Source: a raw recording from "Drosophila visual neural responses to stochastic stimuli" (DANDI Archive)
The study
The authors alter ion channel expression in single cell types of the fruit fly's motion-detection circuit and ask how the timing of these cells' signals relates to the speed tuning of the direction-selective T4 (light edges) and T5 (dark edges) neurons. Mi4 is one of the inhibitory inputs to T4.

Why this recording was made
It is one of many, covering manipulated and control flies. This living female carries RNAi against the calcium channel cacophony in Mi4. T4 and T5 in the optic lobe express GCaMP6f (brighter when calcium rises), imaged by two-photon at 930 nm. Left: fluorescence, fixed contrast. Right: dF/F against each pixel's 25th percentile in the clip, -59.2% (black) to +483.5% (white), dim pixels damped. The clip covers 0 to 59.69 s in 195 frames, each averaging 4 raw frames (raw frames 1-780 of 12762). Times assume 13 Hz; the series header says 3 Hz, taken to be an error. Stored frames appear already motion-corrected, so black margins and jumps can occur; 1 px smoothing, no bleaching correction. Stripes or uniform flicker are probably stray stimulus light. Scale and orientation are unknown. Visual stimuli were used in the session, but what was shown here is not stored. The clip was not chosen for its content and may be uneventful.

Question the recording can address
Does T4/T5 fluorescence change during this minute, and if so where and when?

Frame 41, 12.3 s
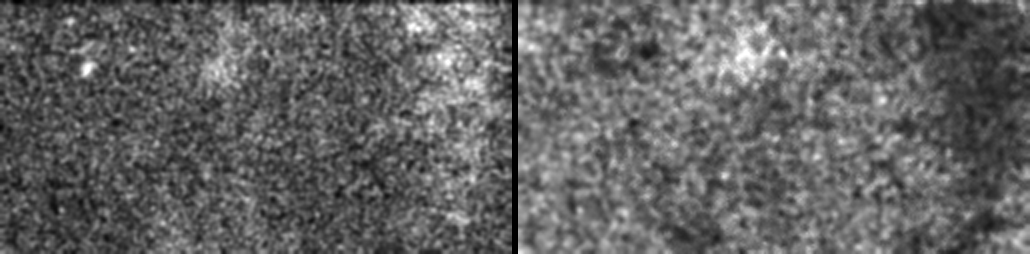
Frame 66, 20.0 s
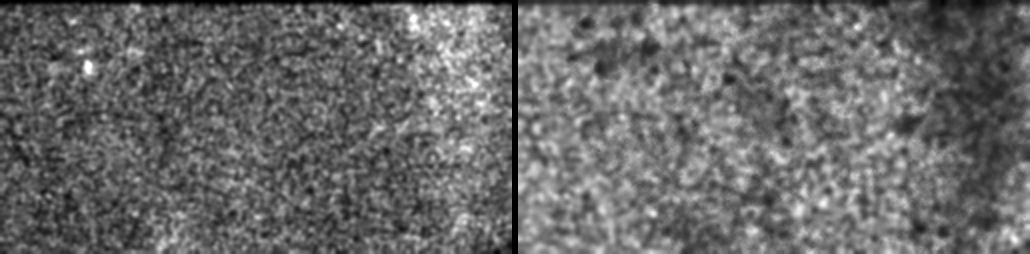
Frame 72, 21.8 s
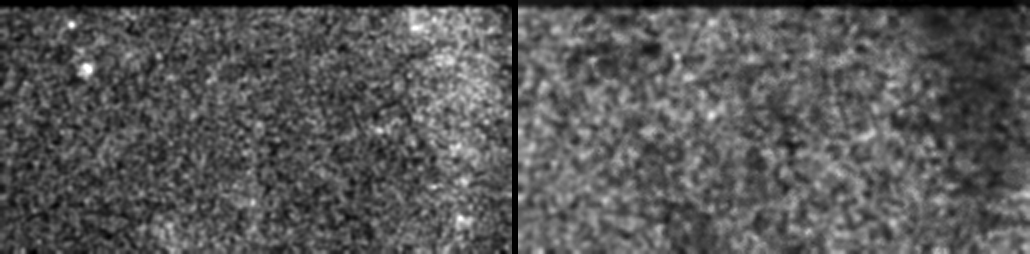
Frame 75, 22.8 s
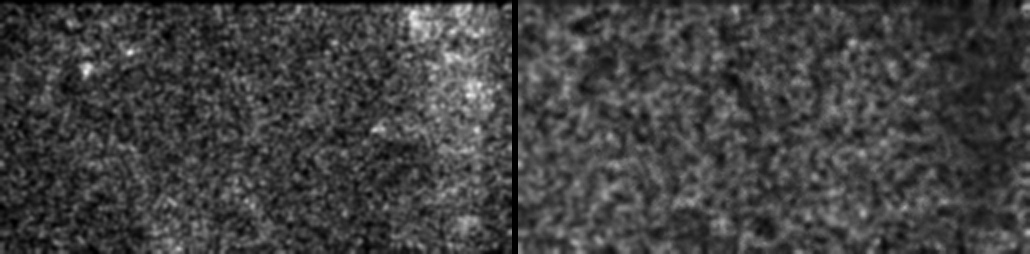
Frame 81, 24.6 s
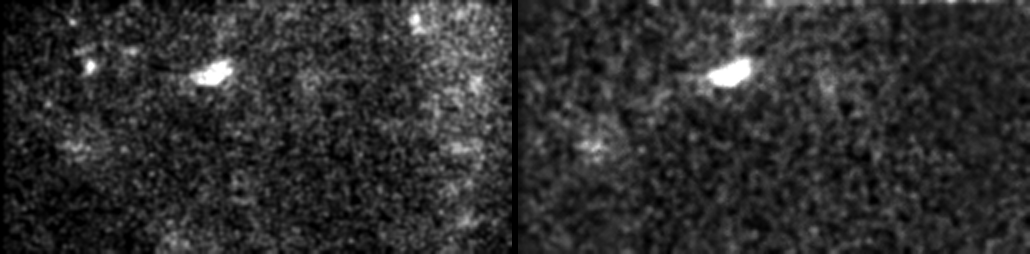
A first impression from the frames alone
Opposite sweeps use side-by-side strips, sorted by direction more than by light polarity. Frames: the clear central sites of the two inward events (12.3, 24.6, 25.5 s) lie nearer the compact spots. Those of the two outward events (33.8, 34.5, 45.8 s) lie nearer the band. At matched depth, 25.5 and 45.8 s are clearly offset, and the offset is perpendicular to the travel. It holds for one rising-light and one falling-light event in each direction. Established: T4 and T5 axons with the same preferred direction share a lobula plate layer, neighbouring layers of a pair prefer opposite directions, and the map of visual space runs along each layer. Inference: the strips may be two adjacent opponent layers, each holding light-edge and dark-edge cells. The competing reading is that some of the same processes answer both directions, which would mean weak direction selectivity and would matter for a fly with an altered T4 inhibitory input. The diffuse activity at 13.5 s is spread too widely to assign to either strip.

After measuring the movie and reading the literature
Opposite motion directions light up neighbouring strips
In one fly, activity of motion-sensing cells ran along two neighbouring strips, one for each of two opposite sweeps (probably moving light and dark edges), in four of five positions checked, which fits the long-known layered map of motion direction in the fly brain.

What cannot be tested comes first. The stimulus, scale, orientation and a layer marker are missing, and each movie has one sweep per direction and polarity. Layer identity and any effect of the RNAi are therefore untested.

What is seen: T4/T5 activity travelled along the central tissue four times, on two rising and two falling background-light ramps, probably light and dark edges sweeping one way and then the other (inference). Inward and outward passages occupied separate strips in 4 of 5 depth bins, about 10-24 raw pixels apart, with light and dark of one direction within 6 pixels of each other. In the fifth bin they merged. Travel order reversed between directions (rank correlations +0.92 and +0.98 against -0.95 and -0.88). Light and dark preferred the same direction in 25 of 29 blocks.

Could processing have made this? Landmarks moved 0-3 pixels, mostly the other way, and unregistered data gave the same 4 of 5 bins. Averaging four raw frames and smoothing can blur strips together, and may create some apparent overlap, but cannot sort them by direction. The one-minute excerpt does limit it to a single sweep per condition.

Repeats are incomplete. Agreement exceeded shuffle in 2 of 5 other movies, both Mi4-cacophony RNAi (70/75 and 16/18 blocks). Centres separated in 4 of 4 full bins in the first but only 1 of 2 in the second. The slo-transgene control was suggestive (17/20 blocks, p=0.053; 3 of 4 bins). The Tm3-slo fly showed no sorting (22/29, p=0.12; 0 of 6 bins), and the CT1-tetanus fly was untestable. Whole-frame map correlations in other movies were low or favoured polarity for dark sweeps.

The best explanation, about 85%, is a pair of adjacent opponent lobula plate layers holding T4 and T5 terminals of shared preferred direction. This is established knowledge: PMC5582866 states the layer rule, PMC7069908 reviews it, and PMC5047565 maps directions in T4/T5 terminals. No new principle is left.

Weak selectivity remains a minor rival. Two inner-strip sites clearly answered outward sweeps, and the both-direction fraction ranges from 2-6% to 15-29% with threshold. It varies as much among three Mi4 flies as between genotypes, so nothing can be credited to the RNAi.

The source paper could not be opened, and its record does not mention the strips. The observation is real; its explanation is well supported but inferred, and ordinary.

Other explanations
1. Same processes answer both directions (weak selectivity, perhaps from RNAi): about 8% as the main account. A few sites do. Both-direction fraction at z>7 (light, dark): this fly 7%, 8%; 15983415 30%, 13%; 15982791 4%, 0%; slo-transgene control 12%, 1%; Tm3-slo RNAi 33%, 42%. Three Mi4 flies and one responding control cannot test a Mi4 effect, and overlapping processes would look the same.
2. Registration or focus shift: under 2%; unregistered data give the same offset. Focus was not measured separately.
3. Stray light or baseline: under 2%; light and dark ramps are opposite yet share a strip.
4. Chance pairing: four events split into two pairs by direction 1 time in 3, so one movie alone is weak on event-level sorting; block agreement and two sister flies strengthen it.
5. Dendritic layers or neurites rather than axon layers: about 5%. The outer left track, active for dark sweeps in both directions, could be a T5 dendrite layer (inference, not tested).

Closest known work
Nearest: PMC5582866 (opened) states that T4 and T5 of one preferred direction project to one of four lobula plate layers, and recorded T4/T5 of all layers. Same principle; differs in known stimuli and no Mi4 manipulation. Left as new: nothing of principle, only another example in Mi4-cacophony-RNAi flies.
PMC5047565 (opened): maps of T4/T5 terminals, four regions for four directions; gratings, so light and dark are not separated.
PMC7069908 (review, opened): T4 and T5 terminals sorted by direction into layers.
PMC13211874 (opened): T4/T5 terminals selected by contrast and direction selectivity using ON and OFF edges; other inhibitory inputs (C2, C3) were silenced.
Maisak et al. 2013 (PMC3830704), cited by these, is not in the open collection and was not read.

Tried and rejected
Registration shift; stray light; sorting by polarity in the central strips; Mi4-specific loss of direction selectivity (not testable with these numbers). Went against the reading: whole-frame same-direction correlations in other movies are low (-0.24 to 0.34), and same-polarity dark correlation is higher in 15982803 (0.59) and control 15983096 (0.21), with 0.17 in 15983415. At z>9 the shuffle test has no power in 15982791 (8/9, p=1.0) and is not significant in 15983096 (9/11, p=0.28).

